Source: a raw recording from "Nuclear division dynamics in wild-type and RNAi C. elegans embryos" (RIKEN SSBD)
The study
A collection of 3D time-lapse DIC recordings of early C. elegans embryos, either wild type or with one gene silenced by RNAi, made to measure nuclear division dynamics.

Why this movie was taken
It is one recording of many, not chosen for what it shows, and may be uneventful. Here cyk-1 (F11H8.4), which encodes a formin, an actin-assembly protein, was silenced by RNAi; the RNAi method and how complete the silencing was are not stated. The set at hand holds another cyk-1 recording and four wild-type (N2) ones. Imaging is label-free DIC, so no marker reports any particular structure. The six panels are six focal planes of the same embryo, 3.5 µm apart, in reading order; a nucleus can pass from one panel to the next. Scale 0.158 µm per pixel. There are 180 frames, 40 s apart, from 0 to 119.3 min; time since fertilisation is not recorded. Anterior is not marked. Each frame was shrunk and divided by its median brightness, so overall brightness cannot be compared over time. Eighteen frames are missing and appear black; these are not events in the embryo.

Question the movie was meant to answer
When and where do nuclei appear, move and divide in an early embryo with cyk-1 silenced, and how does this compare with wild type?

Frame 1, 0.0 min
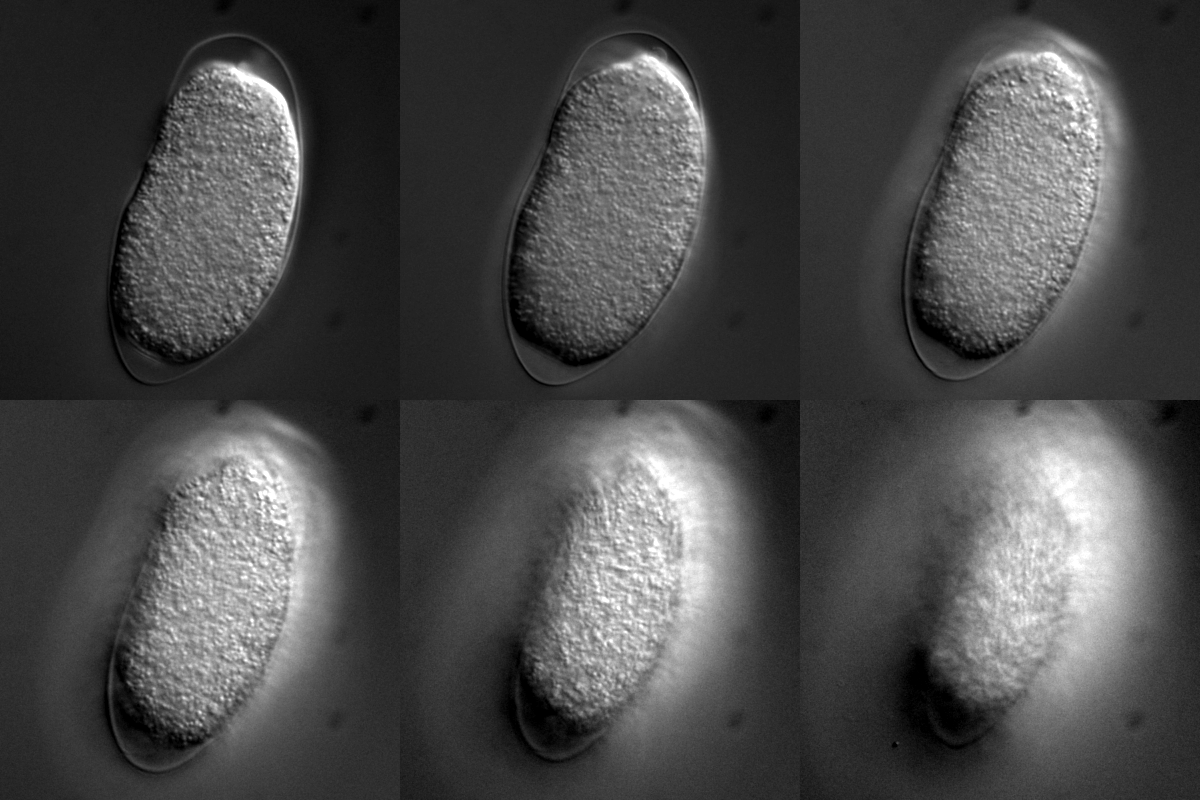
This is a single *C. elegans* embryo, still one undivided cell inside its eggshell. Yolk granules and other organelles pack the cytoplasm and give its coarse DIC texture; nuclei exclude them and so should appear as smooth discs. In wild type, the egg finishes meiosis and discards its surplus chromosomes in polar bodies, then maternal and paternal pronuclei form, meet and enter a spindle. The spindle shifts toward the posterior, and an actomyosin ring cuts the zygote into a larger AB and a smaller P1. CYK-1 is the formin that assembles unbranched actin filaments for that ring and for much of the cortex. From other work, its loss leaves mitosis cycling while cytokinesis fails, so nuclei accumulate in a shared cytoplasm. The recording tests whether that happens here, and how far.

At present no pronucleus is clear in any focal plane, since granules fill the interior throughout. The zygote is therefore probably in meiosis or just past it, before pronuclei have swelled, although a small one could lie hidden between planes. The cell has drawn away from the shell at both ends, and a tiny body at one end may be a polar body. One flank is slightly indented, perhaps by early cortical contraction, but a single frame cannot show movement.

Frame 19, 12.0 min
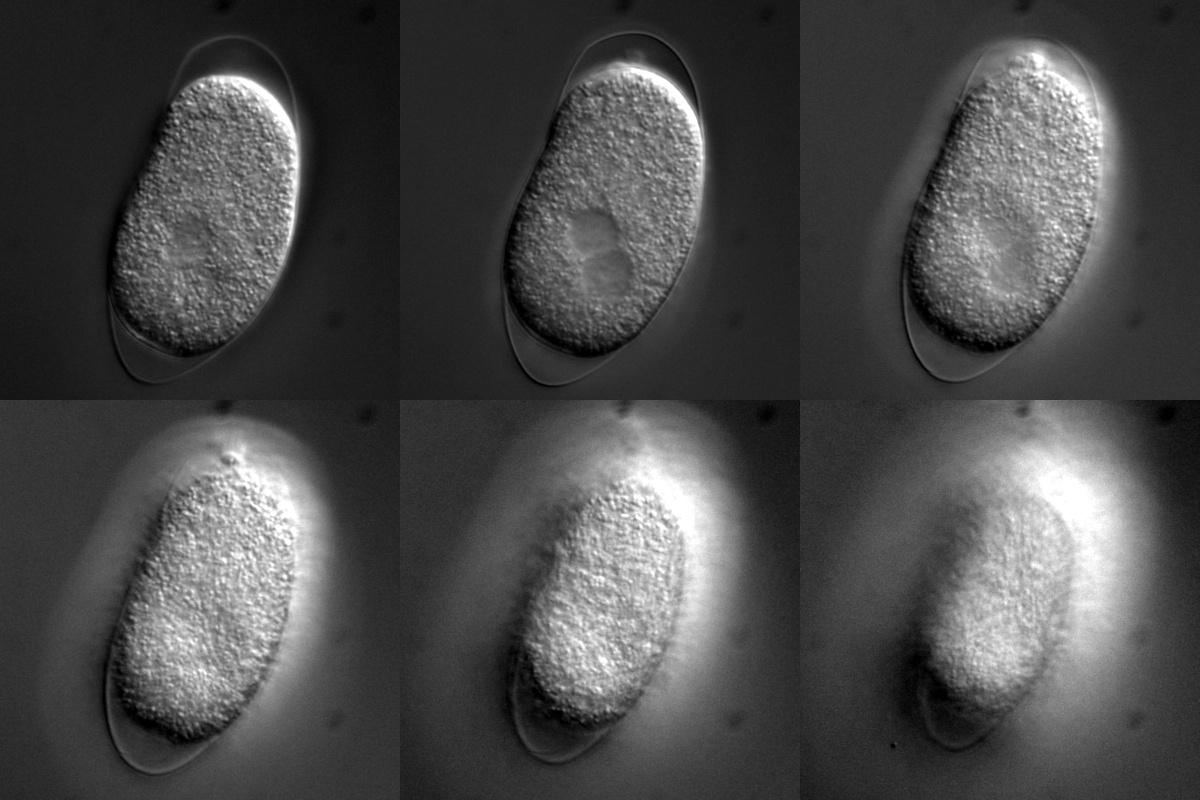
The zygote has left meiosis and brought its two pronuclei together, so the steps before first mitosis proceed with cyk-1 silenced. By 2 min a small granule-free disc appears beneath the probable polar body, with another faint one at the opposite pole. These are most likely the maternal and paternal pronuclei, which marks the polar-body end as anterior. Both swell, probably as their chromatin decondenses and their envelopes import protein. The maternal pronucleus moves inward slowly until 8 min, then more than twice as fast, and by 12 min it abuts the paternal one in the posterior half. In wild type, dynein pulls it along microtubules from the sperm centrosomes, and its speed rises as it nears them; that probably explains the acceleration here.

The early flank indentation has flattened, and no deep pseudocleavage furrow is seen in these frames. A wild-type zygote usually furrows at this stage, so the cortex may be weakly contractile, as expected with too little formin-built actin, though a brief furrow could have been missed.

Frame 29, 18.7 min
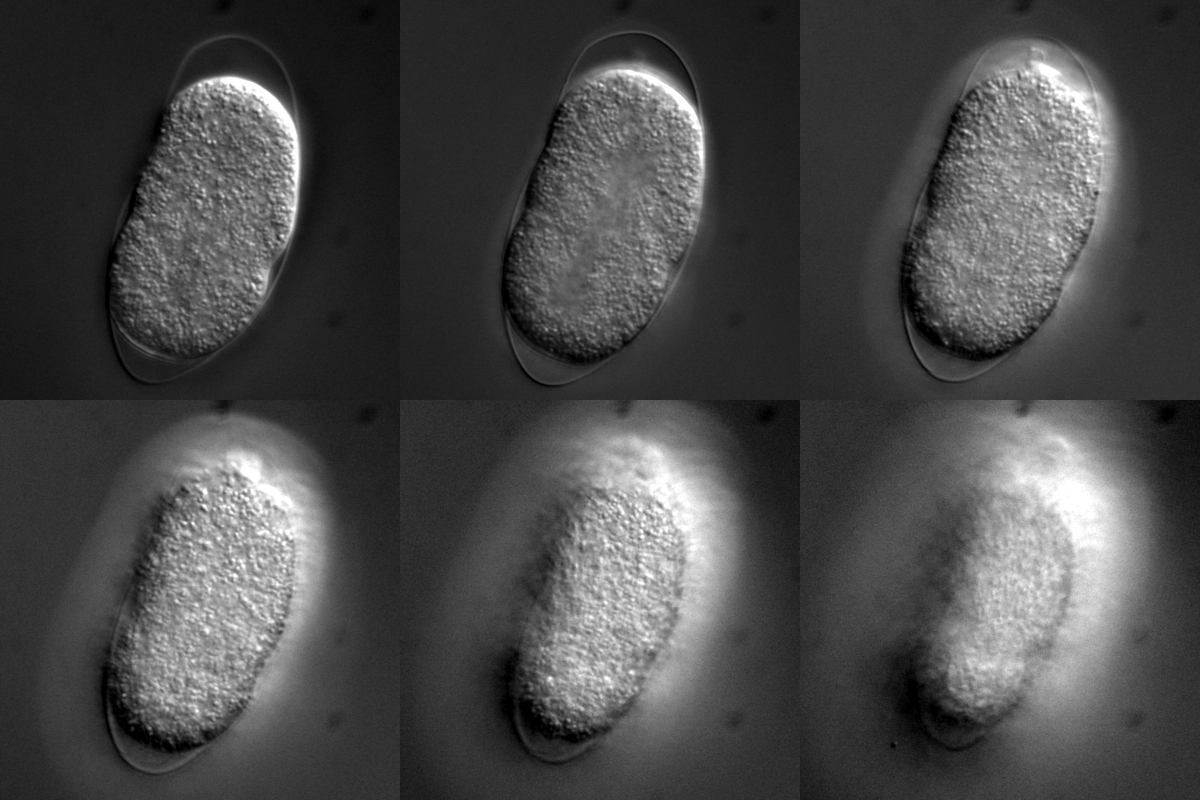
The zygote has gone through first mitosis and is now starting to furrow, though it has not divided. By 14 min the pronuclei no longer lie one ahead of the other: smooth discs sit at about the same anterior-posterior level in neighbouring focal planes. This fits rotation of the pronuclear-centrosome complex, in wild type a dynein-driven turn that sets the spindle along the long axis. The discs lose their outlines by about 15 min, so the envelopes have probably broken down. From about 16.7 min a granule-poor zone stretches along the axis, and by 18.7 min clearings lie toward both ends, as expected when spindle poles separate in anaphase. Microtubules exclude yolk, which makes the spindle region smooth; chromosomes are not visible.

At 18.7 min both flanks indent shallowly between the clearings, slightly posterior of the middle. The spindle is therefore probably signalling through RhoA, and the cortex can still contract somewhat with cyk-1 silenced. Whether residual formin suffices to close the ring remains open.

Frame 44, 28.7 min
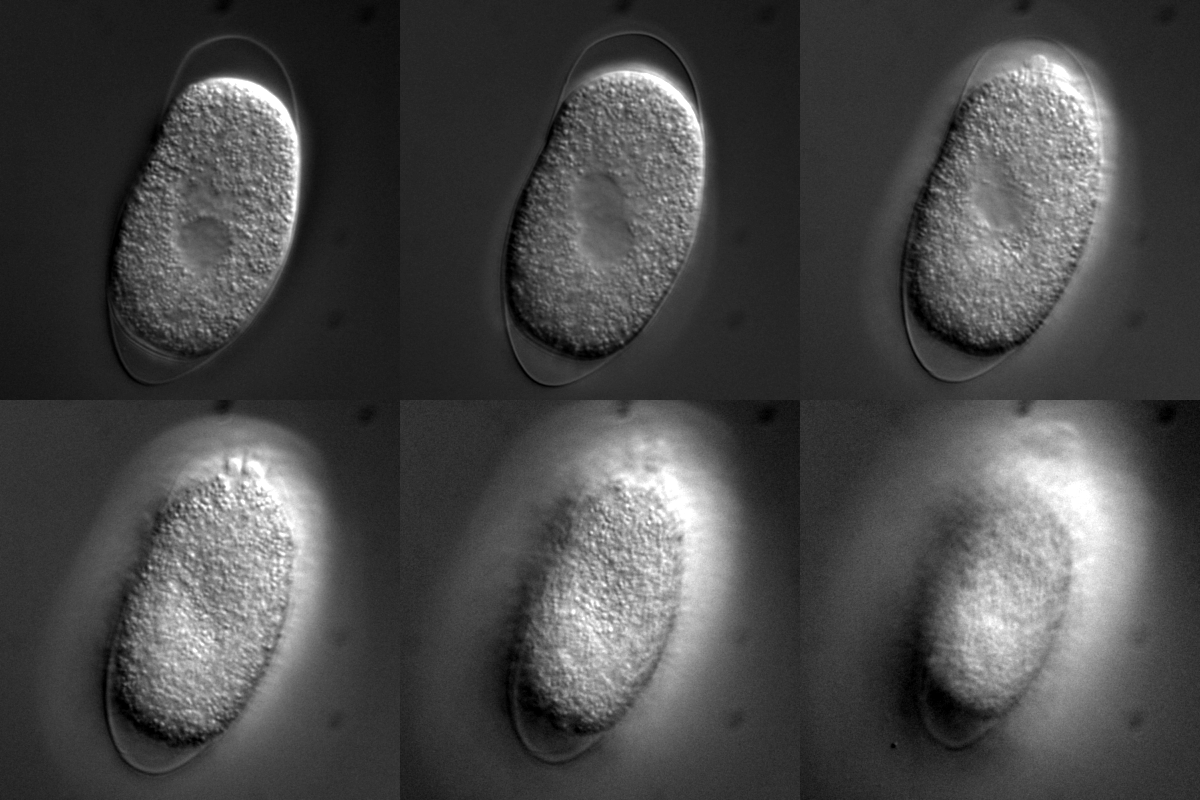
The spindle signals for cleavage, but the cortex cannot complete it: the zygote exits mitosis as a single cell with two nuclei. The furrow deepens on both flanks until about 22 min, is receding by 24 min, and is gone by 26.7 min, with no membrane seen between the nuclei. Some actomyosin contraction therefore persists with cyk-1 silenced, through residual CYK-1 or other actin assembly, but probably without enough formin-built filaments to close the ring.

Nuclear rebuilding proceeds regardless. Smooth nuclei emerge at about 22 min and swell as envelopes presumably re-form and import protein. Their centres stay about 12 µm apart from 22.7 to 24.7 min, while the furrow is still receding, then close to about 9 µm by 27 min, and by 28.7 min the nuclei abut near mid-cell across the first three planes. In wild type a membrane separates AB and P1 nuclei. Here centrosomal microtubules, probably with dynein, can draw both together through shared cytoplasm. Their approach follows loss of the furrow, which fits removal of a barrier, although flow from the relaxing cortex could contribute.

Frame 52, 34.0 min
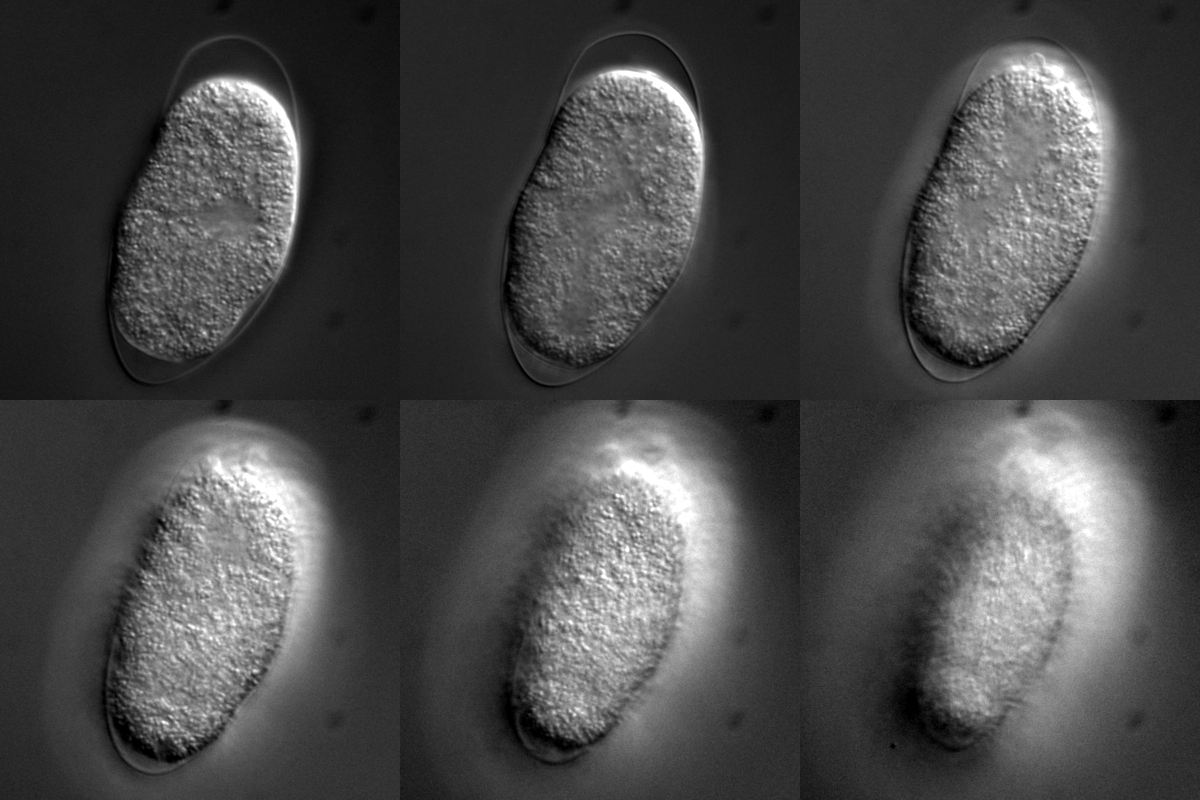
The embryo enters a second mitosis without having divided, so its cell cycle continues despite the failed cytokinesis. The two nuclei stay together near mid-cell until 30.7 min and both lose their outlines by 32 min, presumably through envelope breakdown, about 17 min after the first. In wild type AB leads P1 by roughly two minutes; here any lag is shorter than that, probably because both nuclei share one cytoplasm and its mitotic regulators.

By 33.3 min branching granule-poor tracts replace the nuclei, and at 34 min separate clearings lie near one mid-cell flank, toward the anterior and near the middle, in different planes. Two nuclei should bring four centrosomes, so linked or multipolar spindles are likely, now perhaps in anaphase, but DIC resolves neither chromosomes nor pole number.

Between 33.3 and 34 min the posterior narrows, one flank flattens and the tip pushes further into the shell space. The cortex is therefore probably contracting again with cyk-1 silenced, but no membrane partitions the cell.

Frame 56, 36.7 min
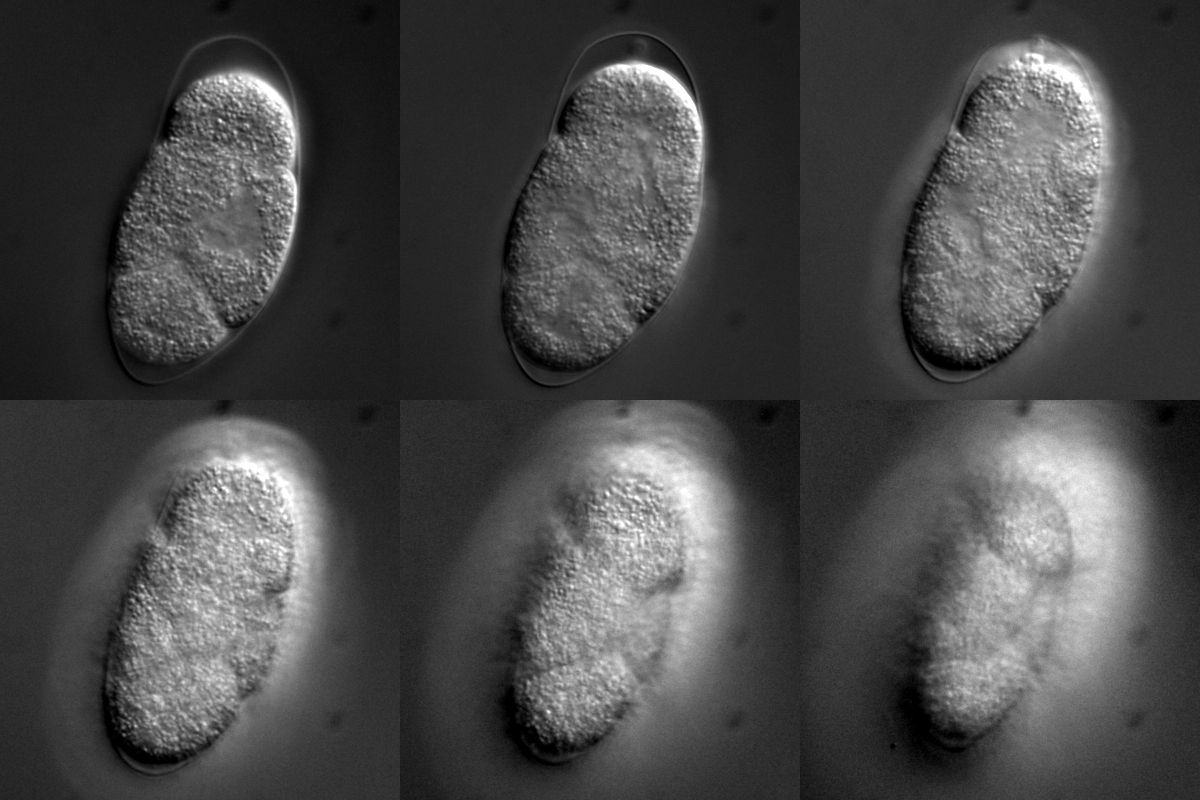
The embryo leaves its second mitosis by launching furrows at two places, a much stronger attempt at cleavage than the first. The posterior furrow bites into both flanks by 34.7 min, so the narrowing at 34 min was probably its onset; by 35.3 min a curved boundary crosses the shallowest plane. Notches about a third of the way from the anterior end follow, clear on both flanks by 36 min, and outline a rounded anterior lobe in the deepest plane at 36.7 min.

Granule-poor clearings now lie in the anterior, in the posterior and at two sites mid-cell in different planes. This fits four spindle poles sharing one cytoplasm, with furrows between their asters, and probably nuclei beginning to re-form. The cyk-1-silenced cortex can thus still contract vigorously, through residual formin or other actin assembly. The middle planes show no convincing complete partition, so the three lobes may remain connected, and the furrows could yet regress.

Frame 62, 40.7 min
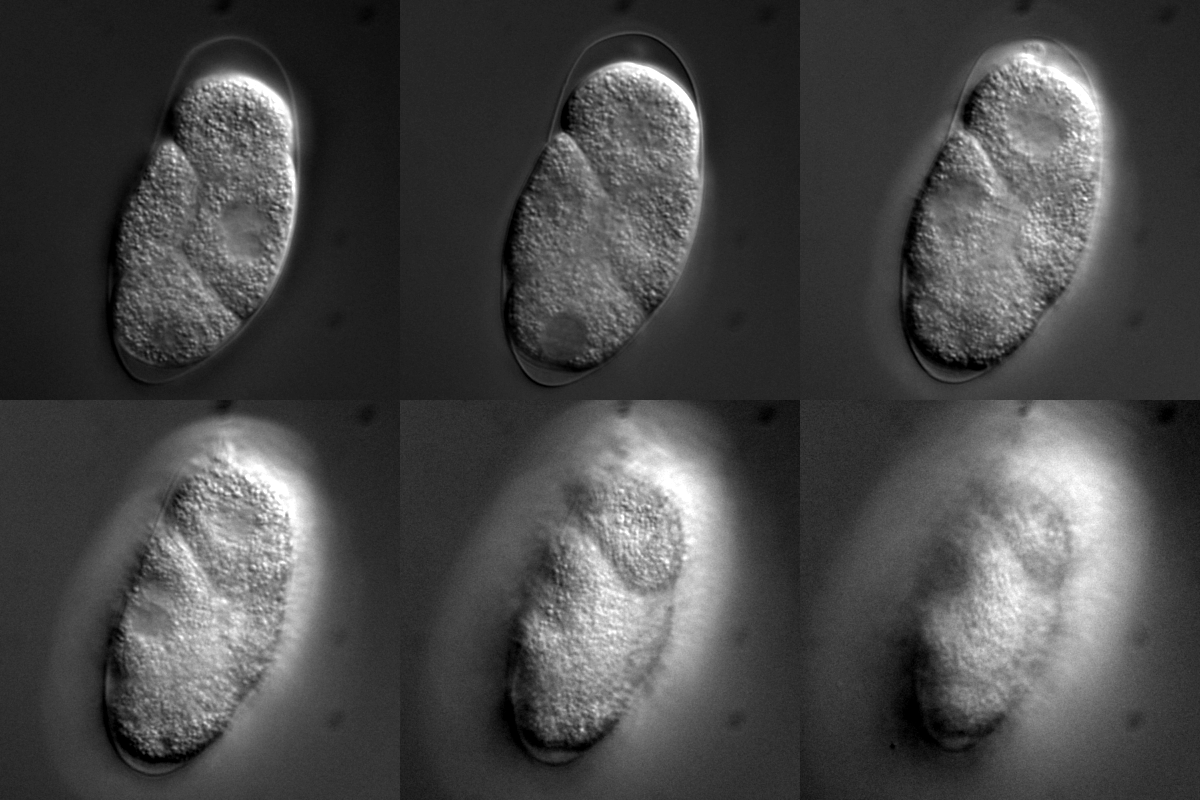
The embryo finishes its second mitosis with four nuclei, while its furrows resolve into one oblique partition. Smooth discs sharpen from about 38 min as envelopes presumably re-form and import protein. By 40.7 min one nucleus lies anterior, one posterior and one near each mid-cell flank, in different planes. Four nuclei fit two largely bipolar divisions, although small extra nuclei cannot be excluded. The posterior nucleus also shifts toward its tip.

The anterior notch deepens inward along one flank and nearly meets the posterior furrow from the other flank. Meanwhile, the boundary across the rest of the posterior fades, as does the anterior furrow on the opposite flank. My earlier three-lobe reading therefore no longer fits: two compartments seem to be forming, each probably with two nuclei. Their layout recalls the wild-type four-cell diamond, but identities cannot be assigned. Contractility thus persists with cyk-1 silenced, yet only some furrows hold. The boundary is faint in the middle planes, so cytoplasmic connections may remain.

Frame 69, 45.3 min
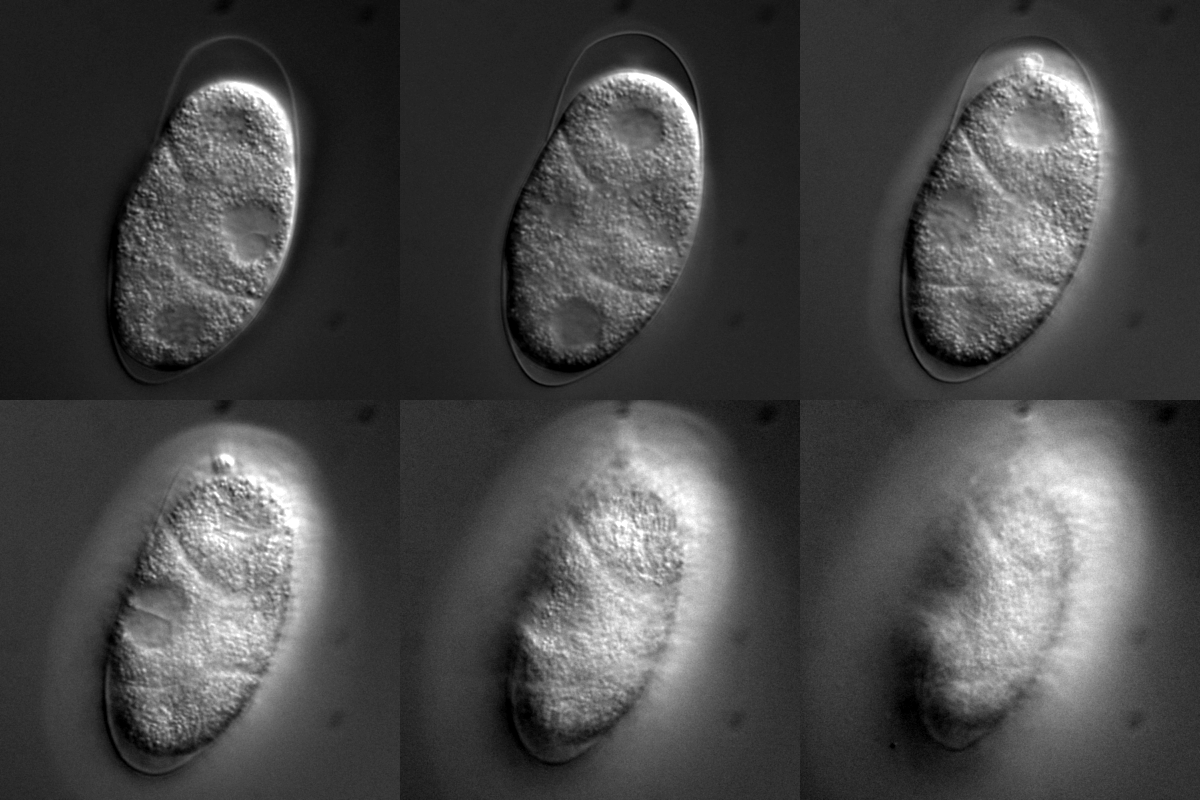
The embryo's cortex relaxes while its nuclei rest intact between mitoses. The deep notches shrink through 42 to 44 min, and by 45.3 min the embryo has a nearly smooth outline. In wild type, finished daughters also flatten together after cytokinesis, so smoothing alone does not mean failure.

In the shallowest plane, however, the middle of the oblique boundary fades, leaving separate anterior and posterior segments. The anterior segment still slants inward from one flank, and by 44.7 to 45.3 min the posterior one crosses much of the embryo in the middle planes. The single oblique partition has therefore not held. With cyk-1 silenced, some furrow membrane probably persists while incomplete parts retract, but DIC cannot show which compartments are sealed.

The anterior and posterior nuclei enlarge and sharpen, presumably by continued import. Each mid-embryo nucleus, by contrast, looks paired: from about 42 min the one near the deeper flank is two abutting discs with a straight shared edge, and by 44 min a similar septum crosses the other. Six nuclear bodies may thus be present rather than four. Linked spindles in one cytoplasm could deliver two chromosome sets to each mid-embryo pole, which would then form twin nuclei; a folded envelope is the alternative. No nucleus has yet lost its outline, so a third mitosis has not visibly begun.

